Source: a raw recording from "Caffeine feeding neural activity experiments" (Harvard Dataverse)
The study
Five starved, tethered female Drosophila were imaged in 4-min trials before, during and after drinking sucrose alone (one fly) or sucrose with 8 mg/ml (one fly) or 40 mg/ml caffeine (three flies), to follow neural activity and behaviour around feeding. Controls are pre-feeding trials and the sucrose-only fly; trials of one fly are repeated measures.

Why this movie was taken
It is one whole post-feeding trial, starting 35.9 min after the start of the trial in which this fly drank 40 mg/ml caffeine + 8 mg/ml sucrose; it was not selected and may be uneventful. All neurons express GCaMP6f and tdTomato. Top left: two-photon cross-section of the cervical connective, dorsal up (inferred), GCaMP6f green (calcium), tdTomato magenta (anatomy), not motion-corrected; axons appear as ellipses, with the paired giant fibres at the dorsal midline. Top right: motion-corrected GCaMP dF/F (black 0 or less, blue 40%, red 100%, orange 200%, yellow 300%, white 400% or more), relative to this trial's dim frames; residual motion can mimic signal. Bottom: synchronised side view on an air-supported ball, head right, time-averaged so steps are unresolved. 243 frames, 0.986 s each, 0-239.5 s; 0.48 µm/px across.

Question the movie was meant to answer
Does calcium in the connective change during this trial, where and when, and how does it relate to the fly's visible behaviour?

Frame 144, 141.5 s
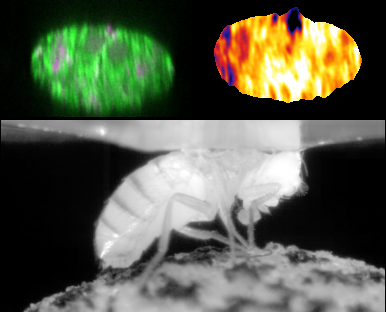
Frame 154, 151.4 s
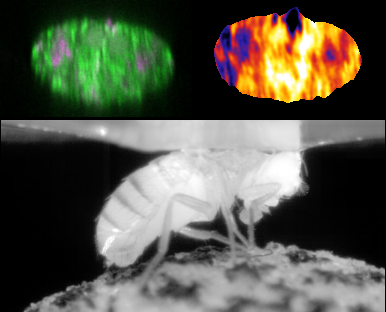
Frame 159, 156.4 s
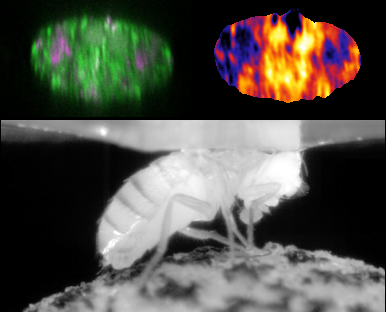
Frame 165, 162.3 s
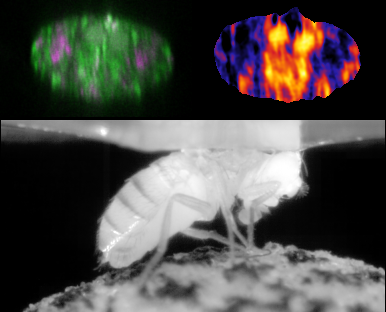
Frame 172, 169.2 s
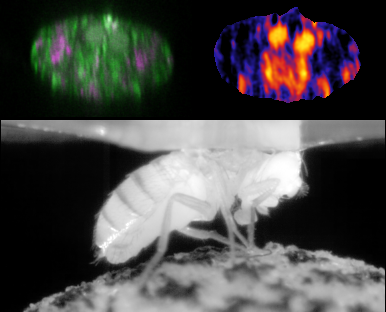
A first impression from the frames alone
The giant fibres join late, peak late and hold calcium for about 90 s without an escape. Seen: both profiles are dark for the first 130 s, rise after the dorsal groups, peak about 5 s after the section as a whole, and remain rounded islands at 162-192 s while neighbours are near baseline. No jump or leg extension appears. Established: giant-fibre spikes normally trigger escape, and GCaMP6f decays in about a second after brief activity. Inference: calcium entered without effective spiking (depolarization block, subthreshold entry or store release) and large axons clear it slowly; output synapses could also be blocked downstream.

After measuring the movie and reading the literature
Giant escape axons peak late in caffeine wave
In one trial of one fly that drank very concentrated caffeine, both giant escape axons peaked several seconds after the rest of a nerve-wide calcium wave and faded over more than a minute; the source paper already reports this pattern, and whether the axons fired or drove an escape cannot be told from this movie.

First, what could not be tested: whether the giant fibres spiked. There is no voltage or muscle recording, no second late high-caffeine movie, and no full-rate side video.

A calcium wave crosses the neck connective about 38 minutes after the start of the feeding trial. The first reader says the giant fibres join late, peak late and hold calcium for about 90 s without an escape. In 2 of 2 giant-fibre profiles, in one wave of one fly, the calcium part holds. They reach half-maximum at 139.5 s and peak at 148.5-149.4 s, 4-5 s after the section, with a half-width of 42-45 s against 18 s. They stay above dF/F 0.5 for about 83 s, or about 75 s in the authors' own corrected panel.

Results against the description: the ventral midline reaches half-rise as late or later, so the giant fibres are last to peak but not to rise. At least six small profiles persist too; four show a second rise at 190-212 s, and two fade smoothly like the giant fibres. The size of the peak lag depends on how much neighbouring light is subtracted (148.5-160 s with 25-50% subtracted).

Could processing produce it? Motion, saturation and neighbouring light do not explain the late phase: tdTomato barely changes, giant-fibre pixels are not clipped, and the core gains at least about twice the ring's signal from 162 s. Neighbouring light may distort the first seconds. Averaging cannot create the tail, but can hide an escape: each movie frame averages about 79 camera frames. Wings were removed and flight muscles degraded, so 'no escape' has little weight. Movements occur at 136-142 s, though similar ones occur without a wave.

None of four other movies shows it (0 of 4; maximum 0.44), but none is from the late high-caffeine period.

Seen: late peak and slow fall. Untested: cause. Slow clearance in a large axon is plausible, but two small profiles with half-decays of 25-30 s show that size is not enough. Depolarisation block, firing and store release stay open. Fly motor terminals show that GCaMP decay depends on extrusion and mitochondria (PMC5818553), and potassium surges with comas are known in flies (PMC3236231).

The nearest paper is the source itself. Hermans et al. (PMC9411199) state that the giant fibres were last to become active and sustained high activity for longer, describe a rigid pose with micromovements, and leave firing versus store release open. Only one trial's decay numbers and the rise-versus-peak qualification are added. I score it low.

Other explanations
Origin of the wave in the GFs (exclusive alternatives, rough shares):
1) Depolarisation block or spreading-depolarisation-like ion failure, 35%. For: nerve-wide, long, ball still; fly brain shows recurrent potassium surges with comas after ouabain (PMC3236231). Against: movements persist; no voltage or potassium data.
2) Prolonged real firing, with output unseen or blocked downstream, 30%. For: GF output is largely invisible in this preparation. Against: no sustained leg extension.
3) Caffeine-driven store release, 25%. Raised by the authors, who call it perhaps unlikely after ingestion.
4) Other, 10%.
Artefacts (separate question): neighbouring light as the whole signal, 3% (late core exceeds ring 2-fold or more; early seconds may be contaminated). Motion or focus, 3% (up to 11 px vertical excursion, but GF tdTomato changes only about 0.2, and the authors' corrected panel agrees).

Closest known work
PMC9411199 (opened): same dataset and same GF lateness and persistence. Left as new: only decay numbers for one trial and the qualification that the GFs are last to peak, not last to half-rise.
PMC3236231 (opened): potassium surges and comas in flies after ouabain or anoxia; similar generalised failure, but no caffeine, calcium or GF imaging.
PMC5818553 (opened): larval motor terminals; GCaMP decay slowed by blocking calcium extrusion or mitochondria; different cells.
PMC6197219 (opened): earlier imaging method; a word search for giant fibres found nothing.
PMC2762903 (abstract only): seizure assay; a lead.

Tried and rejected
- Neighbour light as sole cause: rejected for the late phase only.
- Motion: rejected by tdTomato registration and the authors' corrected panel.
- Saturation in the GFs: rejected.
- GFs last to rise: rejected at half-rise, kept for peak.
- Size as sole cause of persistence: not supported.
- GFs unique in skipping the second rise: rejected; my first draft implied it.
- Simple exponential decay: worse than linear (rms 0.174 vs 0.087 left; 0.169 vs 0.143 right); exponential with free offset fits best (0.040, 0.036) but needs an offset of -3 to -5, which is unphysical.
- Literature searches found nothing closer.
- A check ended in a memory error after the results quoted.

